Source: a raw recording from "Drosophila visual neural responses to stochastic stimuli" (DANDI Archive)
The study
The authors use two-photon microscopy to image neurons of the motion-detection circuit in the optic lobe of living fruit flies viewing visual stimuli. They alter ion channel expression in single cell types to ask how input timing affects the speed tuning of the direction-selective T4 and T5 cells.

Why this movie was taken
The collection records the responses of individual cell types in control and manipulated flies. This is a female control fly with no manipulation listed (Tm3_GC6f). Tm3 neurons, excitatory medulla inputs to T4, carry GCaMP6f, which brightens as calcium rises. One grey fluorescence panel; no structures are labelled. The clip covers 0 to 59.69 s in 195 frames, about 0.31 s apart, each averaging 4 raw frames (1897-2676 of 10105), so faster changes are blurred. Times assume the stated 13 Hz; the series header says 3 Hz, taken to be an error. What was shown during the clip is not stored. Stripes or uniform flicker are probably stray stimulus light. Stored frames appear already motion-corrected, which can leave black margins and jumps. Lightly smoothed, fixed contrast, enlarged 2x; bleaching not corrected. Scale not recorded; the view may be rotated or mirrored.

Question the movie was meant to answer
How does calcium in Tm3 neurons of a control fly behave over time during a visual stimulus session?

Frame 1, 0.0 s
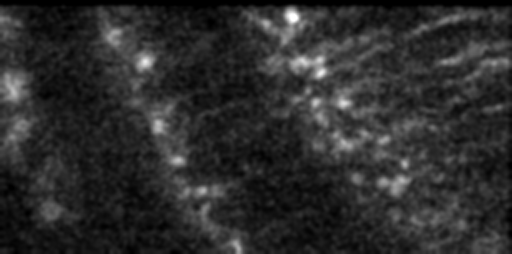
Tm3 neurons carry brightness-increase (ON) signals from the distal medulla to the motion detectors. In other work, lamina L1 cells release glutamate onto Tm3 dendrites in layers M1 and M5; light reduces that release, so Tm3 is relieved of inhibition, depolarises and takes up calcium, with GABAergic inhibition also shaping the response [PMC6845231]. Its cholinergic terminals in layer M10 then excite T4 dendrites [PMC5435463]. Each Tm3 also sends a branch on to the lobula. This control recording asks what GCaMP6f reports from unaltered Tm3 cells during stimulation.

The label falls in tiers that fit this anatomy. The broad zone of puncta, with fine, roughly parallel neurites leading away from it, is probably the distal arbors. The narrow beaded row across the dark gap would be the M9–M10 terminals, with the faint fibre in the close-up an axon crossing between them. Tm3 processes in M10 do not line up with single columns [PMC5435463], so one bead need not mean one column. The larger rounded patches beyond that row are nearly twice as wide as the beads and are probably cell bodies. Tm somata lie in the distal cortex, whereas T2 and T3 somata lie between medulla and lobula [PMC6797552], so these would be other labelled cells; if the view is reversed, they could be Tm3 somata and the tier names would swap.

Calcium is unevenly reported, with bright varicosities against dim neurites, but a single frame cannot separate active calcium entry from dense membrane or high indicator expression. The cells could be at baseline or mid-response; only changes over time will tell.

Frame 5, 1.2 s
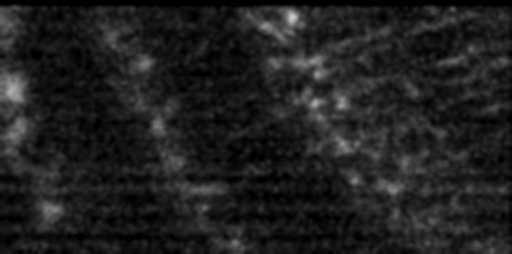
The Tm3 population holds a bright level for about 0.9 s and then loses it. By 1.2 s the M10 beads drop to roughly half and the distal puncta to about two thirds. This is probably a shared fall in calcium: as Tm3 repolarises, perhaps because renewed L1 glutamate inhibits it, calcium channels close and calcium is pumped out. GCaMP6f can decay within a few hundred milliseconds, so the speed fits.

The axon in the gap and the distal neurites dim as well, as expected if calcium falls throughout the cell, since thin processes sink toward the background first. The beads keep their sites and shapes, so a gross shift of the brain is not needed, although one step cannot exclude a small one.

The presumed cell bodies beyond M10 hold steady. Calcium in a soma usually changes more slowly than in a terminal, and these may be other cells, so their lag is not a contradiction. Faint stripes from 0.6 s onward are probably stray stimulus light, suggesting that the screen changed just before Tm3 did.

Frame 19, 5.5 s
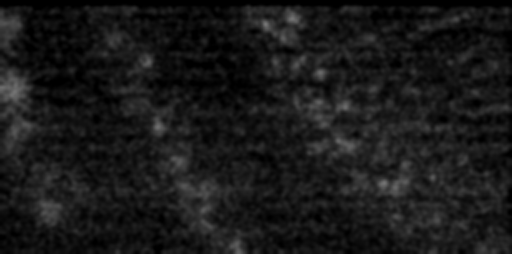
Tm3 calcium settles to a low level here and stays there. The M10 beads fall first and furthest, to about a third of their starting brightness by 2 s; the distal puncta decline more slowly and level off near 3 s. Both tiers then only flicker, and no synchronous ON-like rise appears. Terminals may empty faster because they have a high surface for their volume and strong calcium extrusion.

The same varicosities stay in place as they fade, so the same Tm3 processes remain in view. The fine neurites sink toward the background because they carry the calcium indicator too, and their weakness alone does not show a change of depth. After the initial drop, the slower decline over seconds exceeds GCaMP6f's own decay, so calcium entry itself probably wanes, through adaptation or continued L1 inhibition. Fast bleaching is unlikely well into the recording.

The presumed cell bodies lose about a third of their signal, but gradually over 4 s. A soma that clears calcium slowly, and integrates its input, would lag the terminals in this way. The stripes give no usable stimulus timing.

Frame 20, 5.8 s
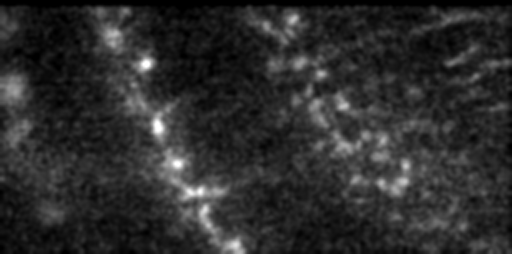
The Tm3 terminals in M10 fill with calcium abruptly: within one 0.31 s step their beads brighten nearly fourfold at their former sites. The distal puncta about double, and the parallel distal neurites more than double and become traceable again. A shared depolarisation that opens calcium channels could act this fast, and the larger gain in M10 fits stronger calcium entry at output terminals.

Short neurites now appear between the beads, and one process reaches into the gap toward the distal medulla. These are Tm3 processes carrying the same indicator, so they should emerge from the background when calcium rises; a return of the brain to an earlier depth is possible but is not required.

The presumed cell bodies beyond M10 brighten too, by about a quarter, so they share the direction of the change at a much smaller size. The background also lightens, probably stray stimulus light, but by far less than the beads gain. If the screen has become brighter, relief from L1 inhibition would explain the rise, as expected of an ON cell.

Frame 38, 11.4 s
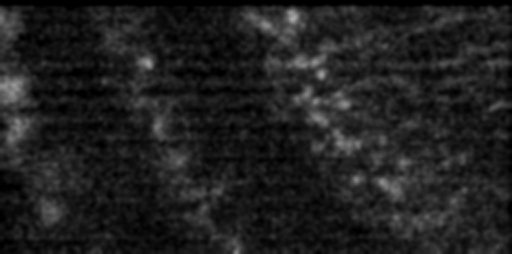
Tm3 calcium rises and falls repeatedly within a raised phase. The M10 terminals peak at 6.2 s, dim by 6.8 s, brighten strongly at 7.7 s, fall by about half at 8.3 s, peak again at 9.5 s and are low at 10.2–10.5 s. The distal medulla puncta follow the same sequence with smaller swings. Beads keep their places and the parallel distal neurites stay traceable, so these are probably real bouts of calcium entry and removal.

Changes shared by many terminals suggest common drive. The background, probably stray stimulus light, also jumps from frame to frame here, unlike its steadiness before 5.8 s, and its brighter moments at 7.7 and 9.5 s coincide with bead peaks. A flickering screen that alternately releases Tm3 from L1 inhibition and restores it would fit, though no stimulus record confirms it.

A brief recovery at 10.8 s is followed by a fall in both tiers, and by 11.4 s the beads are at well under half their peaks. The neurites dim with them, while the presumed cell bodies remain at the higher level they built up over the phase, as slower somatic calcium would.

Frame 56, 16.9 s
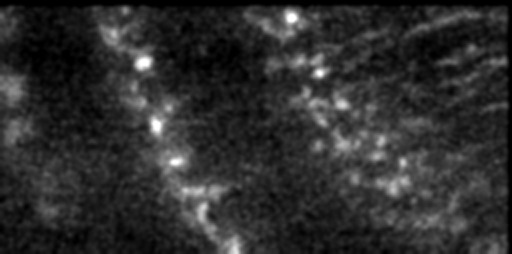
Tm3 calcium stays low for about 4 s and then rises sharply in the medulla. The M10 terminals and distal puncta fade to their dimmest at 15.1–15.4 s. By 16.0 s the beads are more than three times brighter at the same sites; they then sag by about 40% at 16.3–16.6 s and rebound higher by 16.9 s, with the distal puncta following. Calcium entry during shared depolarisation could recruit terminals this fast, and the quick sag shows that the drive is not one sustained step.

This low-then-high sequence repeats the one near 5.8 s, about 10 s earlier. The background, probably stray light, is steady through the low phase and dips at 16.3 s before brightening at 16.9 s, roughly in step with the beads. That fits an unchanging screen followed by a flickering one that intermittently relieves L1 inhibition.

The distal neurites brighten with the other Tm3 processes, and the branched M10 process is recognisable even while dim. The presumed cell bodies gain only modestly by 16.9 s, as expected of somata that accumulate calcium slowly.

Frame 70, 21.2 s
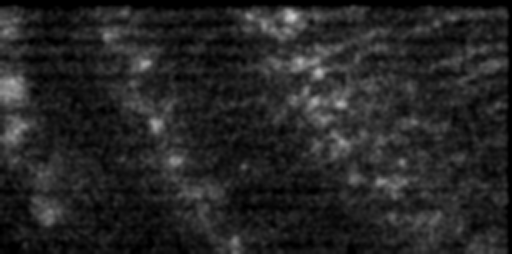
Tm3 calcium fluctuates around a raised level for about 4 s, then drops. The M10 terminals dim by 17.5 s, peak again at 18.2 s, sag to a trough at 19.4 s and brighten again by 20.3 s. The distal puncta follow more weakly. At 17.5 s the distal neurites stay traceable while the beads lose much of their signal, as brief repolarisation between bouts of calcium entry would predict.

Between 20.6 and 21.2 s the beads lose more than half their signal and the distal puncta about 40%. Similar drops came at 1.2 s and about 11 s, and rises at 5.8 and 16.0 s, so raised and low phases of roughly 5 s alternate. That regularity favours stimulus epochs. The stray background light is at its brightest near 20 s, when the beads are also high, and it falls as Tm3 drops; stripes return at the same time. The screen has probably switched from flicker to a pattern that drives Tm3 poorly.

The presumed cell bodies reached their highest level of this phase near 20.3 s and simply hold it as M10 falls, consistent with slower calcium clearance in a soma.

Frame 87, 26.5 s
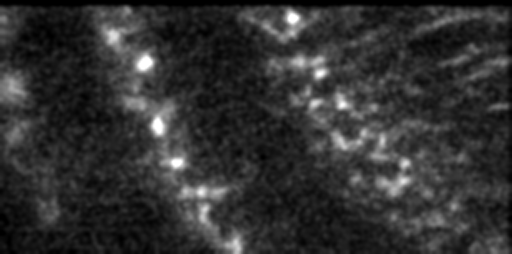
Tm3 terminals stay low in calcium for about 4 s and then refill abruptly. The M10 beads and distal puncta fade gradually to their dimmest by 25.5 s; at 25.8 s, one step later, the beads are more than three times brighter at the same sites, and by 26.5 s about five times. The distal puncta double in the first step and triple by 26.5 s. Slow decline followed by fast rise would fit waning calcium influx, perhaps through adaptation or continued L1 inhibition, then a shared depolarisation that opens calcium channels. The larger gain in M10 may reflect stronger calcium entry at these output terminals.

Strong rises near 5.8, 16.0 and now 25.8 s repeat about every 10 s, strengthening the case for a timed visual stimulus. The distal neurites brighten again with the rest of the cell, and a forked M10 process was already resolved at 23.1 s while dim, so focus is not the main cause.

The presumed cell bodies also take part, but slowly: they fade through the low phase and regain about half as much again by 26.5 s, still climbing. They lack only the speed of the terminals.

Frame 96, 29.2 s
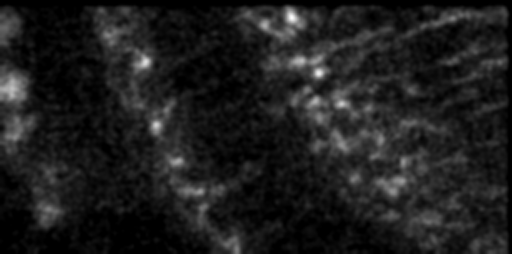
Tm3 terminals in M10 lose calcium in two steps: the beads weaken from 26.5 to 28.0 s, partly recover by 28.6 s, then fall to about 60% of that level by 29.2 s. The distal medulla puncta dim less. The beads keep their sites, the forked M10 process stays resolved and the distal neurites remain crisp, so this is clear evidence for calcium leaving the terminals. The fall within a few tenths of a second fits channels closing and calcium being pumped out as Tm3 repolarises.

The background darkens sharply at 29.2 s too, probably from less stray light. That removes a little bead signal, but the bead loss remains after allowing for it; if the screen also dimmed, renewed L1 inhibition could explain the fall. Such a link would be ON-like, and the recurrent flicker of stray light within raised phases makes it plausible. It may be only a dip within the raised phase, like that at 17.5 s.

The presumed cell bodies stay level once the darker background is allowed for. They do not follow this fast dip, as expected if somatic calcium averages the input over seconds.

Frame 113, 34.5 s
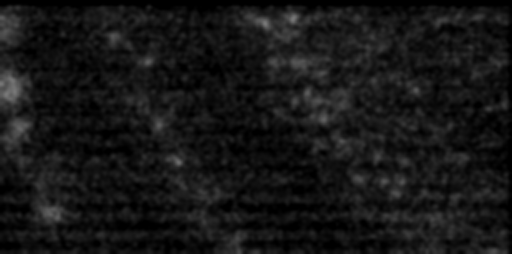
Tm3 terminals in M10 reach the bottom of their dip at 29.5 s, refill, then drop into another low phase. Their beads double within one step at 29.8 s, with the distal puncta gaining about half, so the 29.2 s fall was indeed a dip within the raised phase. The refill follows a rebound of the stray background light, as renewed relief from L1 inhibition would predict. Both tiers stay fairly bright to 30.8 s, weaken at 31.1 s and lose about half by 31.4–32.0 s, then decline further to their dimmest at 34.5 s. The quick step fits shared repolarisation that closes calcium channels.

This drop follows those near 1, 11 and 21 s by about 10 s, strengthening the case for stimulus epochs. Stray-light stripes return at 31.1 s, before the main fall, and the background becomes steady, as if a screen change came first and Tm3 calcium followed, though the stimulus is unknown.

At 32.0–32.6 s several distal neurites remain traceable while the beads are weak, favouring calcium loss; by 34.5 s the neurites too have sunk toward the background. The presumed cell bodies lose about a third of their signal, but over some 3 s rather than in one step.

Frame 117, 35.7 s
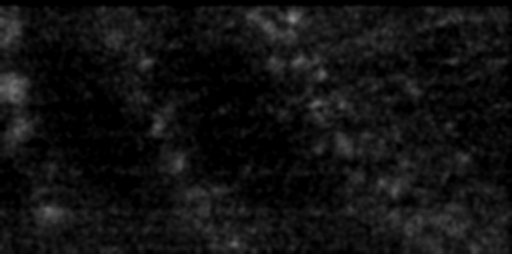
Tm3 cells stay in their low-calcium phase, with no population-wide rise through 35.7 s. The M10 beads and distal puncta keep roughly their places and only flicker: two beads look clearer at 35.4 s but fade again by 35.7 s, and no distal punctum gains lastingly. Calcium influx is probably just balancing extrusion near baseline, as expected if L1 inhibition persists or the current pattern drives Tm3 poorly.

The stray-light stripes, strong at 35.4 s, largely vanish at 35.7 s and the background falls to its darkest so far, so the screen has probably changed while the terminals are still dim. At 31.1 s the stripes likewise returned before the main calcium fall, which supports the stimulus leading Tm3 rather than the reverse. If the roughly 10 s cycle holds, a rise is due about now, but none is visible yet.

The distal neurites remain faint, as thin processes with little calcium should, and the presumed cell bodies are near the bottom of their own slow decline.

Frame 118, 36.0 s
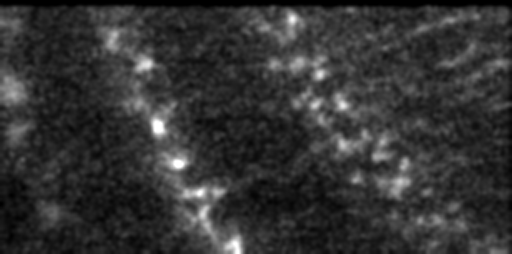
Tm3 terminals in M10 fill with calcium again as the expected rise arrives, about 10 s after those near 5.8, 16.0 and 25.8 s. Within one 0.31 s step the beads brighten about fourfold at the same sites, and the distal puncta gain about two and a half times. A shared depolarisation that opens calcium channels could act this fast. The dark gap lightens too, probably from stray light; if the screen brightened after its darker moment at 35.7 s, less glutamate from L1 would release Tm3 from inhibition, as expected of an ON cell. That background gain is far smaller than the bead gain.

Hazy glows become compact beads, and the forked M10 process and distal neurites emerge, because every indicator-filled process brightens above the background at once. The presumed cell bodies brighten as well, by about a fifth, so this step has the same direction in all compartments and differs only in size. A small depth change cannot be excluded in a single step, but it is not needed, and one that recurred every 10 s would be a strange coincidence.

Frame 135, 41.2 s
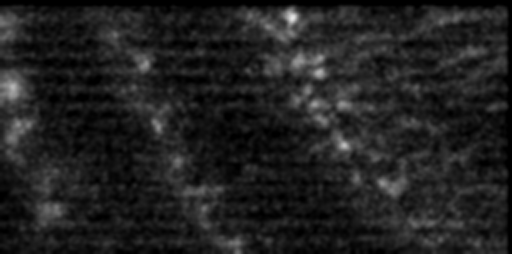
Tm3 terminals in M10 fluctuate in calcium through another raised phase, then lose it. Their beads peak at 36.3–36.6 s and stay bright at 36.9 s although the background darkens, so stray light falling on the detector did not make the 36.0 s rise. They weaken to 37.5 s, rebound at 37.8 s, dip to about half their peak at 38.8 s, recover by 39.4 s, then fall through 40.3 s to a low level at 41.2 s. The distal puncta hold up better until the last steps. Crisp distal neurites at 38.8 s favour brief closing of calcium channels.

Earlier raised phases also contained dips, at 8.3, 19.4 and 29.5 s, but their spacing from the onset varies between about 2.5 and 4 s. A variable sequence of light changes, rather than a fixed pattern, could drive them.

The final drop extends the roughly 10 s series, again with stray-light stripes and a steadier background. The presumed cell bodies climb for the first second, keep most of that gain to 41.2 s and do not follow the faster dips, consistent with slow somatic calcium.

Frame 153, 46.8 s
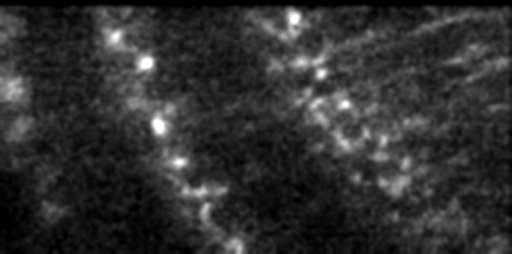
Tm3 calcium drains slowly through another low phase, then rises sharply in M10. The M10 beads and distal puncta fade at the same sites to their dimmest at 44.9 s, as expected if L1 inhibition or a weak stimulus keeps calcium entry below extrusion. At 45.8 s the beads are three times brighter within one step, and the stray-light stripes are gone. This extends the series of rises roughly 10 s apart and favours repeating stimulus epochs.

The two tiers recover unequally: M10 is already bright at 45.8 s, while the distal puncta have only doubled and keep gaining to 46.8 s. Distal arbors receive the L1 input, so this probably reflects stronger calcium entry at the output terminals rather than earlier depolarisation there. From 45.8 to 46.8 s the upper M10 beads gain about a third while the forked process hardly changes, so the terminals are not driven equally.

At 46.2 s the background is very dark yet the beads remain bright, so stray light does not make this rise. The presumed cell bodies, dimmest late in the low phase, brighten gradually to 46.8 s.

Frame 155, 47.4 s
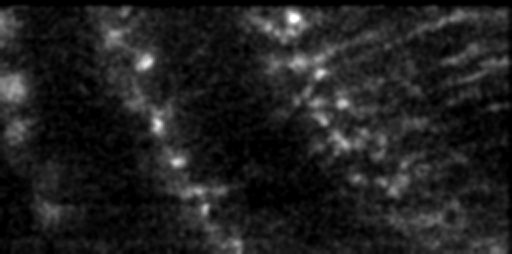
Tm3 terminals in M10 lose calcium soon after their rise, while structures stay resolved. Some beads weaken already at 47.1 s, and all the main ones are dimmer by 47.4 s, with a loss of about a fifth on average at unchanged sites. The distal puncta dim less. Channels closing as Tm3 repolarises could lower calcium this fast, through either the cell's own transience or renewed L1 inhibition.

The distal neurites become, if anything, clearer as the beads fade, which argues against defocus. The background also darkens by 47.4 s, probably because there is less stray light; that removes a little signal from every structure, but the bead loss is larger and may be the response to a darker screen.

Similar early weakenings came near 6.8, 16.3, 27.7 and 37.5 s, so this dip probably belongs to the response to a changing stimulus. The presumed cell bodies keep climbing slowly through the dip, as somata that integrate calcium would.

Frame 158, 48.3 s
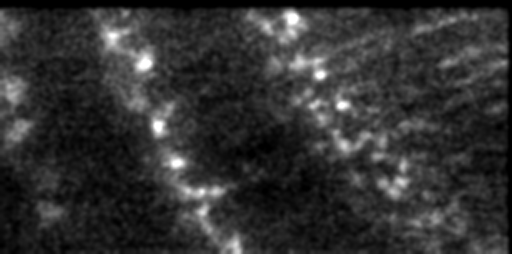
Tm3 terminals in M10 finish a brief calcium dip and refill. Their beads fall further to a trough at 47.7 s, recover by 48.0 s and by 48.3 s are about twice as bright as at the trough, at the same sites. Closing and reopening of calcium channels could act this fast, perhaps as light changes restore and then relieve L1 inhibition. The stray background light was darkest at 47.4 s and lightens from 47.7 s, one step ahead of the beads, the order expected if light drives an ON cell. Its change is far smaller than the beads' gain. Several distal puncta brighten too, but less.

The timing resembles the earlier rebounds near 7.7 and 18.2 s, each about 2 s after its main rise, which favours repeated drive within the raised phase.

The distal neurites stay crisp at the trough and soften slightly as the beads brighten, so refocusing explains this rebound poorly. The presumed cell bodies stay nearly level throughout, too slow to follow the dip and recovery.

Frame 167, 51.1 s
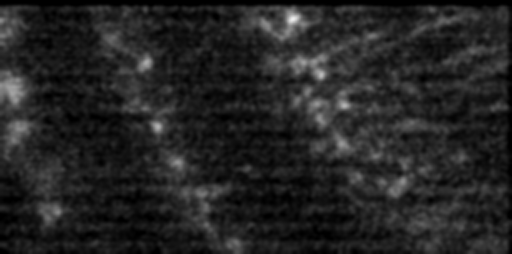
Tm3 terminals in M10 hold raised calcium for about 2 s, with brief fluctuations, before entering another low phase. Their beads weaken at 48.6 s, are strong through 49.8 s, dip slightly at 50.2 s, recover by 50.5 s and then lose about half their signal by 51.1 s. This drop extends the series near 1, 11, 21, 31 and 41 s, and stray-light stripes return with it, favouring a stimulus switch that leaves Tm3 poorly driven. Calcium channels closing across the terminals could act this fast.

At 51.1 s the beads remain compact at their sites and several distal neurites stay traceable, so calcium loss explains most of the fall. The darker background removes only a little signal. The distal puncta lose about a third, less than the beads, while the presumed cell bodies stay near the plateau they reached in this phase, as their slow calcium would.

Unlike the deep dips at 8.3, 29.5 and 38.8 s, the late dip in this phase is slight, so the drive within a raised phase probably varies from one presentation to the next.

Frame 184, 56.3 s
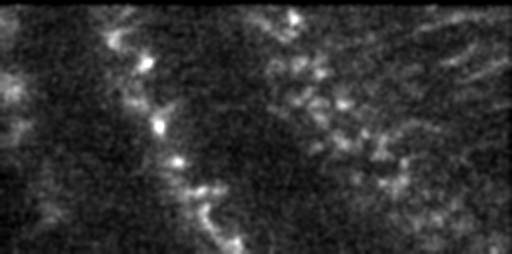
Tm3 terminals in M10 run down their calcium over about 4 s, then refill abruptly. Their beads keep weakening to about 55 s while several distal neurites stay traceable for most of that time, as expected if calcium entry falls below extrusion. By 54.5–55.4 s the neurites and distal puncta have also sunk close to the background and the presumed cell bodies have lost about a third of their signal, so the whole labelled population is near its minimum.

The beads begin to brighten by 55.7–56.0 s and at 56.3 s are nearly four times their low level at the same sites, the sixth such rise about 10 s apart, and the stray-light stripes have gone. Such regularity favours a repeating stimulus that depolarises Tm3. The distal puncta rise about two and a half times and exceed their 51.1 s brightness, but by less than the beads exceed theirs, consistent with stronger calcium entry at output terminals.

The distal neurites reappear, some as different segments from frame to frame, so small depth jitter is possible. The presumed cell bodies have regained only part of their loss, in keeping with their slow rise.

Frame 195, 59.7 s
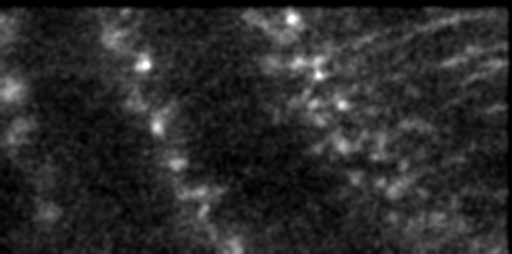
Tm3 terminals in M10 stay in their raised-calcium phase after an initial peak. Their beads weaken from 56.3 s to a trough at 57.2 s, recover to a plateau about a fifth below the peak from 57.5 to 59.4 s, and slip slightly by 59.7 s, at unchanged sites. The lower beads and forked process lose about a third, whereas the uppermost bright bead loses little, so terminals do not decline in step. Waning calcium entry after the initial depolarisation would fit Tm3's transience, while the plateau suggests that drive continues.

The distal puncta do not share the overall fall: they climb from 56.3 to 58.8 s as the distal neurites become brighter. The presumed cell bodies also gain by 56.9 s and hold most of that gain. Slower accumulation of calcium away from the output terminals would explain both, although a slight tilt could add to it.

The clip ends before the drop due near 61 s. Overall, the roughly 10 s cycle in unchanged structures makes stimulus-linked Tm3 calcium the likeliest driver; without stimulus timing or a calcium-independent marker, its exact size remains uncertain.

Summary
Tm3 neurons are ON cells of the medulla. In other work, light reduces glutamate release from L1, which relieves Tm3 of inhibition, and GABAergic inhibition also shapes the response [PMC6845231]; Tm3 depolarises, calcium enters, and its M10 terminals excite T4. Here GCaMP6f reports alternating raised and low calcium phases of about 5 s each. The presumed M10 terminals brighten abruptly, mostly within one 0.31 s step, near 5.8, 16.0, 25.8, 36.0, 45.8 and 56.0 s, and drop near 1, 11, 21, 31, 41 and 51 s. On average they are about 2.9 times brighter in raised phases, the distal puncta and neurites about 2.3 times. Within raised phases the terminals dip and recover within a second or two, as at 28.6–29.8 and 46.8–48.3 s. In low phases they fade over several seconds, as expected if calcium extrusion exceeds entry. The rounded patches beyond M10, probably cell bodies, follow the same cycle weakly and slowly. Averaged over the low phases, the same processes appear with the same sharpness as in raised phases, so the neurites' fading is mainly loss of signal, not defocus; small, fast depth jitter remains possible.

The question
The movie answers much of this. Tm3 calcium cycles with a period near 10 s, strongest in M10, with faster fluctuations during raised phases and no lasting loss of signal: beads at 59.7 s occupy the same sites as at 0.0 s. The contrast between 16.9 and 34.5 s shows the cycle best. Stimulus drive is likely: a second control fly recorded over the same frame numbers has abrupt rises near 26, 36 and 46 s, and the stray light flickers strongly in raised phases but is steady in low ones. Within raised phases brighter stray light accompanies or just precedes brighter terminals, which supports ON polarity. The stimulus itself is not stored, so neither polarity nor latency is established, and 0.31 s sampling hides Tm3's fast kinetics.

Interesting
1. M10 terminals change more than distal puncta, for example at 45.8 and 51.1 s. Calcium channels may be concentrated at output terminals, or distal arbors may be more heavily filtered by local inhibition. Confidence is moderate, since indicator and background differ between tiers. Co-expressing a calcium-independent red marker and imaging single Tm3 cells with voltage and calcium sensors would test this.

2. The presumed cell bodies rise by about a fifth, building up over 2–3 s and decaying over several seconds, without following fast dips. Somatic calcium may integrate activity that terminals resolve. Confidence is moderate that they are cell bodies and low for which cells: if the beaded row is M10 they should not be Tm3 somata, which lie in the distal cortex, and if the view is reversed the tiers would swap names. Tracing their fibres in a stack would decide.

3. Terminal brightness follows the stray-light flicker within raised phases, at zero to one frame's delay, while the presumed cell bodies hardly do. Tm3 may be reporting a fluctuating screen throughout each 5 s epoch, which would explain why a transient cell stays raised so long. Confidence is moderate, since light scattered from Tm3 itself could contribute. Recording the screen with a photodiode at a faster frame rate would test it.

